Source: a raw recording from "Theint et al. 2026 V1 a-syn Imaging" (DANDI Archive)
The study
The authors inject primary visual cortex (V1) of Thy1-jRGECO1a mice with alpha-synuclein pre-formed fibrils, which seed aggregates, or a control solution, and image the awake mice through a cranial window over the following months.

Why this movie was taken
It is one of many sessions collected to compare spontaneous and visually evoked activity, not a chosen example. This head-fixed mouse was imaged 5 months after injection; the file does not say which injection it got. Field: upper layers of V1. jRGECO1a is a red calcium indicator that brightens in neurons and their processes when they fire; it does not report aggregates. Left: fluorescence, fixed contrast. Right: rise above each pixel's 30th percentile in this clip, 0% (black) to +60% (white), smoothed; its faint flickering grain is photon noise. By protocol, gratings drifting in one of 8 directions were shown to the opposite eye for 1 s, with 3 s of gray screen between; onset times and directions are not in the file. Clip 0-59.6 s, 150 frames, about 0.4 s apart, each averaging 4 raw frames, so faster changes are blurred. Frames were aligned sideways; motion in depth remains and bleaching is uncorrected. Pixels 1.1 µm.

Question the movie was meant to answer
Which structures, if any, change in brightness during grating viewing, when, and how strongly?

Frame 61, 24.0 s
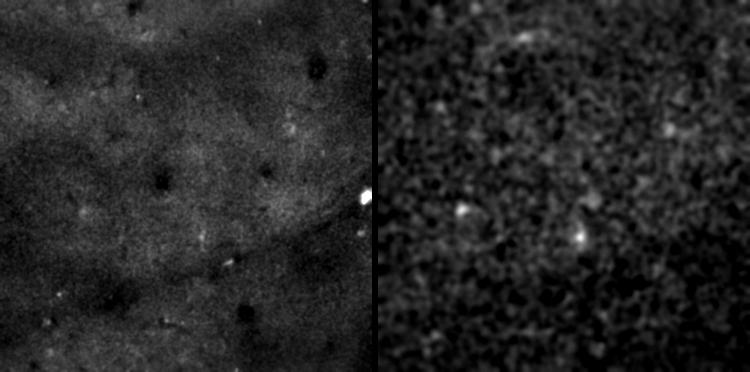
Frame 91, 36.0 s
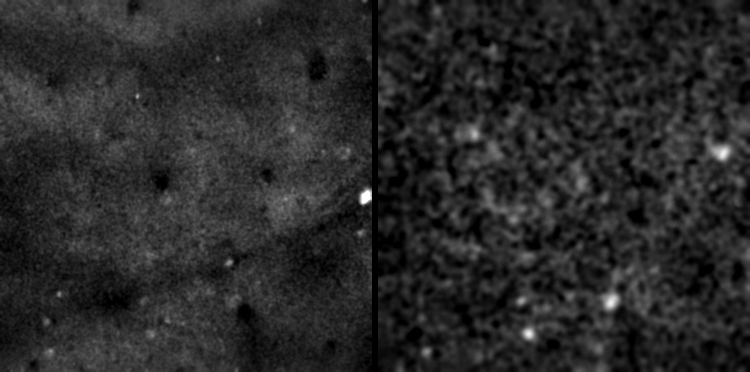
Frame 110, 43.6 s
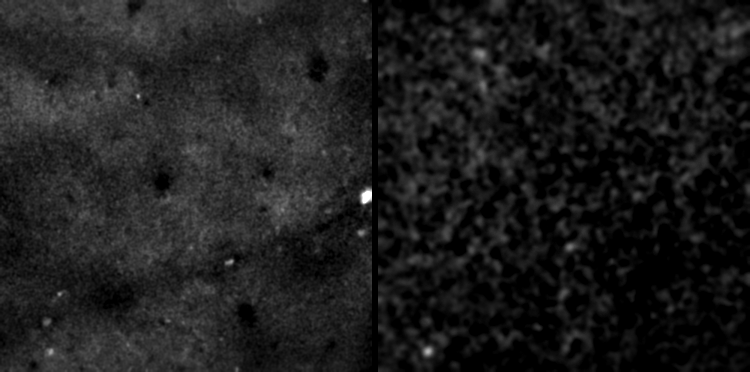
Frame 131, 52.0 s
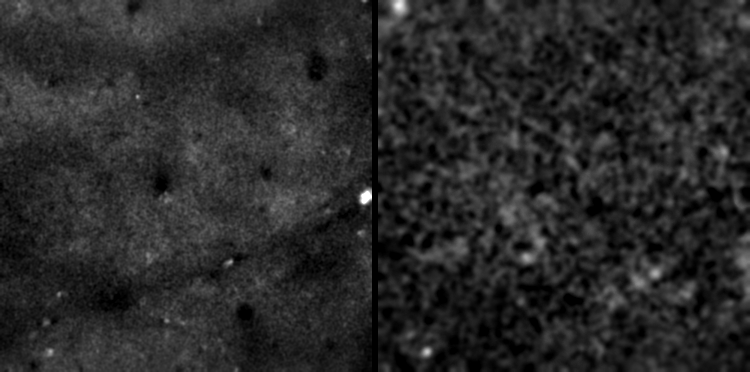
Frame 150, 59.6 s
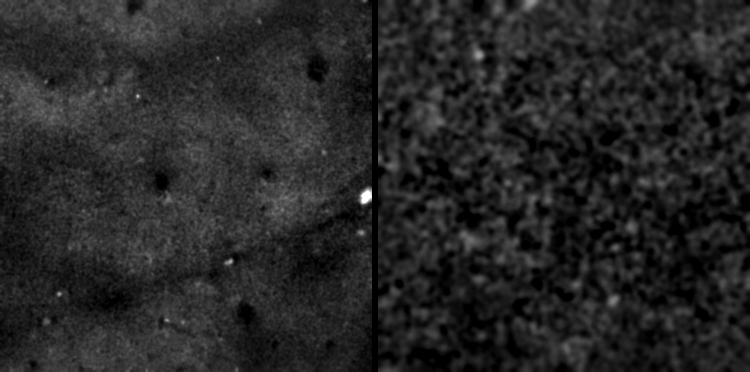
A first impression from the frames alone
A second, separate site lights up at 24.0 and 56.0 s, exactly 32 s apart. Seen: a short bright site appears at the same place in the rise map at 24.0 s and again at 56.0 s and is not evident in the other frames shown; at 56.0 s a brightening is also visible in raw fluorescence there. Inference: this is probably a soma or process preferring the grating that recurs every eight trials. It prefers slots where the ring-shaped neuron is weak, so it supports a fixed eight-trial order independently of that cell. The earlier notes do not mention this recurrence. Two events only, and other sites bright at 24.0 s do not return at 56.0 s.

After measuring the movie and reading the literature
A brain spot answers every fourth stripe pattern
In one minute of recording, a small spot in one mouse's visual cortex brightened most on four of 14 moving-stripe presentations, each four presentations apart (8, 24, 40 and 56 s), as expected if it prefers one stripe angle shown in a fixed repeating order, though the stripe directions themselves are not recorded.

What could not be tested comes first: the stimulus directions are not in the file, and the clip covers 600 of 1500 raw frames, so only 14 full trials are available. Tuning is therefore inferred.

In visual cortex many neurons prefer one stripe orientation. If eight drift directions come in a fixed order, such a cell lights up on a regular beat. The first reader saw a spot flash at 24 and 56 s and proposed a 32-s (eight-trial) beat.

The flashes are real. At row 37, column 146 the ring-subtracted signal rises 24% and 28%, the two largest events of the minute. Sideways shift was 0.25 px or less, the site was not saturated, and 0 of 400 other places matched the pair. Depth motion was not measured.

But the beat is better described as 16 s. The four strongest of 14 trials are at 56, 24, 8 and 40 s (23, 15, 14, 13%). Leaving out the two trials that led to its selection, 8 and 40 s are the best pair of the rest (p=0.015). This holds for 131 of 162 analysis settings, the worst giving p=0.33. A bias to 24/56 s over 8/40 s is present in all 162 settings (median ratio 1.66) but rests on two trials each, so the reader's 32-s preference may be partly right as a direction bias. Three spots said not to return at 56 s do return, at 47-60% of their size.

The field supports a cycle. In this movie 20 of 34 sites chosen on trials 1-6 kept their four-trial class later (8.6 expected, p=0.004); 14 did not. In the same mouse's black-screen recording 14 of 55 did, which is chance. Among four other grating movies the four-trial cycle is clear in one (same mouse, 17 of 33), marginal in two and absent in mouse 967 (4 of 26). Mouse 123 follows an eight-trial cycle more clearly (23 of 26; p=0.001). The spot itself was not found in the same mouse's other session, perhaps at another depth.

The best reading, about 80%, is one orientation-tuned cell or cluster in an eight-direction order with opposites four trials apart, as in the sequential order used by an awake-mouse study (PMC9789112). Tuning in this indicator line is known (PMC6181368). Averaging four frames gives ten per trial and cannot create a 16-s beat; the clipped rise map and selected stills probably hid the weaker events from the reader.

The source paper could not be opened. Nothing here concerns alpha-synuclein. The use is practical: trial class may be recovered where the stimulus log is missing.

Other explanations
1. Site responding strictly every 8 trials (first reader). For: 24 and 56 s are the largest events, and the bias to them is present in 162 of 162 settings. Against: 8 and 40 s are the next two of 14 trials. Strict form about 8%; a bias on top of orientation tuning about 40%, included in the main reading.
2. Chance coincidence at this site. For: adjusted p is only 0.015 and up to 0.33 with some settings, one site, 14 trials. Against: 20 of 34 sites share four-trial classes, and spatial null 0 of 400 for the pair. About 8%.
3. Motion in depth or whole-field brightening. For: the whole field brightens about 6% every 4 s and depth motion is uncorrected. Against: ring subtraction, shifts 0.25 px or less, different sites in different slots. About 3%. Depth motion was not measured directly.
4. Tuned neuropil patch rather than a soma: not separable; leaves the tuning reading unchanged.
5. Running or arousal every 16 s: not recorded; unlikely, since the ring neuron has another slot (correlation with the site -0.12). About 1%.
Processing: 4-frame averaging gives exactly 10 frames per 4-s trial, so by arithmetic it cannot make a 16-s beat; the 30th-percentile map clips weak rises, which probably hid the 8 and 40 s events from the reader, along with the chosen stills; traces here use the raw panel. The excerpt limits the count to 14 trials.

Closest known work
Nearest opened: PMC9789112 (passages): awake mouse V1 two-photon imaging, 8 directions in sequential order 0, 45 ... 315 deg, so opposites are four trials apart; neurons fitted with a two-peaked tuning curve. Differs in GCaMP6f, 4 s gratings, 10 s gray, Shank3 mice. Left as new: only that this clip's site and field follow such a cycle; no new biology.
PMC6181368 (passages): Thy1-jRGECO1a V1 neurons tuned to 8-direction gratings; anaesthetised, larger signals.
PMC9981605 (passages): V1 orientation tuning in rotating versus random sequences; no 8-direction 4-s cycle.
PMC8643497 (abstract only): cortical dysfunction after striatal alpha-synuclein seeding; different question.

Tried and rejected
Strict 32-s period: not supported; 16 s fits better. Motion sideways and saturation: not supported. Finding the site in the mouse's other session: fields register at r=0.72 with a 42-row offset; no clear recurring response at the mapped point or its neighbours. A four-trial cycle in mouse 967: not found; held-out peaks at lags 3 and 5 (10.0 and 10.6%) come from few noisy sites, so no claim of another order. Mouse 123: lag 8 strong (23 of 26 sites above the rest) but held-out lag 4 is 2.9% (SE 2.8), so the four-trial part is weak there. In rec_16235720 the eight-trial test is at chance by site count (18 of 33).

